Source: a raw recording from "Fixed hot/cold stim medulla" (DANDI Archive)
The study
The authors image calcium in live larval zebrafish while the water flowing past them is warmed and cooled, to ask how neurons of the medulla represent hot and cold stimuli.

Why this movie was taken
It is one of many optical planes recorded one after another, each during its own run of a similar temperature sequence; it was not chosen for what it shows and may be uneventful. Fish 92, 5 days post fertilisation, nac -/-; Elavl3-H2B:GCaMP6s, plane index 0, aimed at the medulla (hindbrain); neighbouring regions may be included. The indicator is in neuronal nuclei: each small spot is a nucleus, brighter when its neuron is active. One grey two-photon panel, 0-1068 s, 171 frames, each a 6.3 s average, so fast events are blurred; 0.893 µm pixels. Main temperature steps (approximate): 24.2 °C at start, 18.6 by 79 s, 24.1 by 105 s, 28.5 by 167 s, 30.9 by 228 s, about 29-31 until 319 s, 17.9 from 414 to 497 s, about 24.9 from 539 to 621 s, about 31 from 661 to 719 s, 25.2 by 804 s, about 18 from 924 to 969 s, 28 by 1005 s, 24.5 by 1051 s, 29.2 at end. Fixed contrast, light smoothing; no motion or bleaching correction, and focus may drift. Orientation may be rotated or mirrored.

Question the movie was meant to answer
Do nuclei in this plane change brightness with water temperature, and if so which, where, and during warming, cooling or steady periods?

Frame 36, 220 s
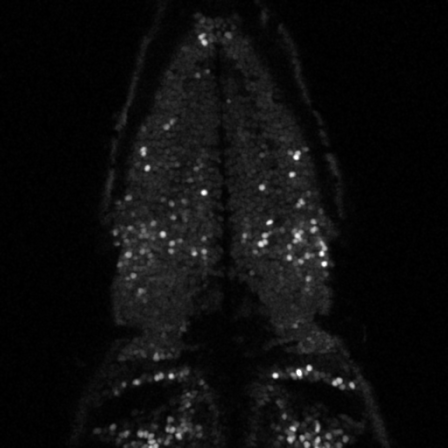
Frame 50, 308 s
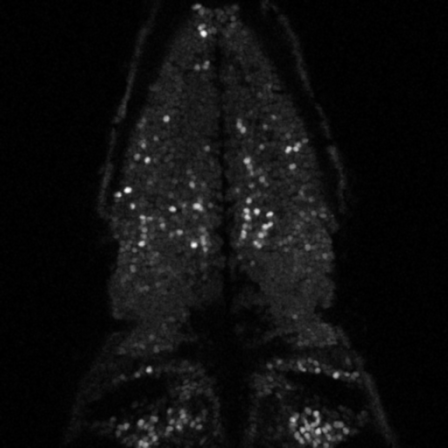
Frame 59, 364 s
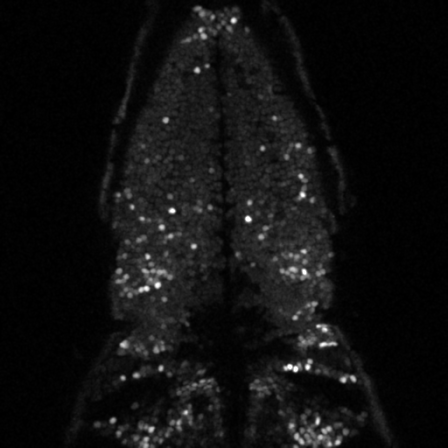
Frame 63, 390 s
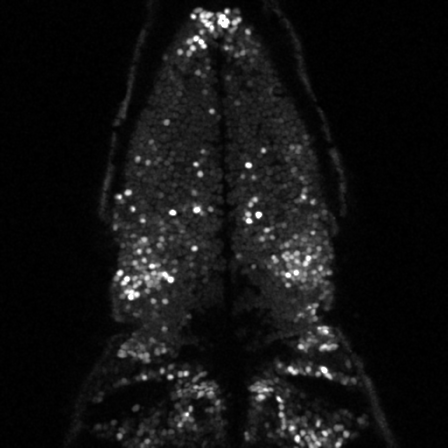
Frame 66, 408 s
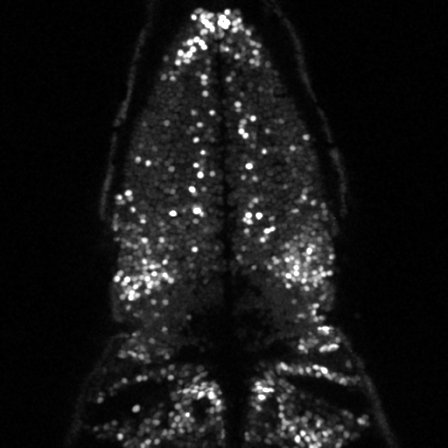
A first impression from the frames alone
A one-sided medial constellation recurs on rewarming, and its mirror side fires in another warming. Seen: a small scattered set of medial neurons lights on the same side near each rewarming. Its layout looks alike at 515, 986 and 1068 s, with partial overlap at 94-107 s. The notes do not mention that at about 635 s, early in the heating from 25 °C, many neurons in roughly the mirrored territory light on the opposite side, while the usual side has only a few. The 1068 s event starts from about 24.5 °C, so prior deep cold is not required. Inference: warming may trigger a lateralised ensemble whose side varies, as expected of a turn command, rather than a fixed one-sided thermosensor. Depth shifts near 986 and 1068 s, and one-sided bursts at steady 25 °C, leave chance possible.

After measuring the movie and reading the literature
A hindbrain cell cluster bursts more during warming
In one fish larva's hindbrain, the same six neurons on one side burst together in most warmings of the water (6 of 8) but also at other moments, and a second recording shows a similar group on the opposite side as well, so this is probably half of a left/right pair; whether it drives movement was not tested.

Three things could not be tested: whether these cells drive movement (no tail or eye record), whether the left partner lies in the main plane (no z-stack), and whether other fish have them (0 of 2 other fish gave a matching field). Left/right alternation was tested and not found (37).

What is seen is a small right-hand group, six nuclei 23-38 um from the midline, that recurs. Overlap of bright nuclei between episodes beats chance in 6 of 6 frame pairs, for example 12 shared between 100 and 1061 s where 0.9 is expected (13). The frames register well (8), and blind search recovers the group (34).

Its link to warming is real in this run but loose. It responds at 6 of 8 warming segments, one only at the boundary (37), yet 7 of 15 bursts fall outside warming, including two at steady 25 C (25). Choosing the cells only from steady bursts returns the same six, and their activity elsewhere is 0.87 in warming against 0.02 otherwise, best of 171 shifts (34). In plane 3, a second run of the same fish, the link is marginal: ranks 0.05-0.11, with 7 of 21 right and 5 of 10 left bursts in warming (25, 34).

The reader's mirror event at 635 s is a single left-biased burst (12 left, 3 right nuclei, 37) that does not mirror the right group (13). A better sign of pairing is plane 3, where all six right cells have counterparts within 2.3 px (22, 25; no formal null) and a compact left group appears, nearly uncorrelated with the right (25, 26, 34, 37). One-sidedness in the main run is not strict: two left cells follow at r about 0.5 (18), and left-homologue positions rise in 3 of 6 right bursts (37). In plane 3 the right leads 4 warmings and the left 3 (37), so a change of dominant side between runs is not shown.

Could processing have made this? There is no depth projection and nearly the whole run was used (2565 of 2576 raw frames). Averaging 15 frames into 6.3 s cannot place bursts in the same nuclei repeatedly, but it hides order, so true synchrony and fast left/right switching are unresolved. A single optical section could create the one-sided look.

Paired premotor or gaze cells recruited more often by warming fit best, as inference; sensory rate-of-warming cells or a response to the flow schedule remain open, since bursts near 803-810 and 860 s occur in both runs (25). The nearest work opened, PMC10171858, shows steady temperature reshaping the left/right turning circuit (20, 28). What is left as new is bursting at warming steps, in one fish.

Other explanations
1. Optical-section effect: the main movie looks one-sided because the left ensemble is out of plane (about 50%; compatible with the explanation above). For: left-homologue positions nearly dark (25) and anticorrelated with plane-3 left (25); depth drifts. Against: left patch matches plane 3 as well as the right (0.61 vs 0.59, 22; up to 0.74 vs 0.70, 26), but far below the 0.92 within-movie ceiling (26).
2. Bilateral sensory cells for rate of warming, not motor (about 25%). For: warming rank 1/171 with independently chosen cells (34). Against: 7 of 15 bursts outside warming, a weak 621-661 s response.
3. Response to the stimulus schedule, flow or arousal rather than to warming (about 20%). For: bursts at 803-810 and 860 s, near the end and start of cooling, occur in both runs (main right, plane-3 left, 25), so they may not be spontaneous. Against: steady 565 and 596 s bursts, away from any listed step. Flow was not recorded in what I could read.
4. Gaze rather than swim-turn cells: inseparable here, included in the 50% premotor/gaze estimate.
5. Fixed one-sided warmth sensor (about 3%): against are bursts at steady 25 C and a left counterpart in plane 3.
6. Chance or drift (about 2%): 6 of 6 overlap tests and blind search (13, 34) speak against it.

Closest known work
Nearest: PMC10171858 (Wolf 2023, passages opened, 20 and 28): bilateral turning region (ARTR) recorded at steady 18-33 C; left/right alternation speeds up and mean activity falls with temperature. Same: lateralised hindbrain circuit modulated by temperature. Left as new: bursts during warming steps, in a territory that appears more caudal (no atlas registration).
PMC4841782 (Dunn 2016, passages opened, 21 and 31): ipsilateral turn-tuned cells in ARTR, diffusely in rhombomeres 4-6 and in inferior olive. Same: lateralised hindbrain groups, transients of 5-10 s. Differs: turns recorded, no temperature.
PMC12803470 (passages opened, 36): hidden Markov analysis of ARTR and swimming across bath temperatures; same circuit, steady temperatures.
PMC5608914 (Wolf 2017, passages opened, 39): gaze-tuned oscillating hindbrain population and rhombomere 4-6 saccade cells; suggests temperature gradients might be relayed to it. Differs: visual.
PMC6936144 (passages opened, 38): eye-movement cells in rhombomeres 5-8; source of the gaze rival.
PMC8456632 (opening only, 17): temperature and exploratory behaviour.

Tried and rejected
Mirror-match of the 634-640 s left set: not above chance (13); mirrored right cells lie 3.5-13.1 px from the nearest left-set cell, and plane-3 left homologues 5.8-14.4 px (37). Exclusivity in plane 3: none (37). Run-to-run side switch: dropped, 4 of 7 vs 3 of 7 in plane 3 (37). Hierarchical clustering (30) found the plane-3 left group but missed the known main-right group, and its mean correlations were no higher ipsilaterally than contralaterally in any of 6 movies, so its negatives do not count. The seed search (34) passed its positive controls but also returned other one-sided groups: main left 3 vs 0 with unrelated timing (warming rank 0.50), fish 91 5 vs 0 (rank 0.16), and lateral plane-3 9 vs 2; one-sidedness alone is therefore not distinctive. No group in planes 1 or 12 or fish 73 or 91 had a warming rank below 0.10. Mean side brightness (12) is dominated by cold-active columns. The first warming test (18) used cells picked on warming frames and was replaced (34).

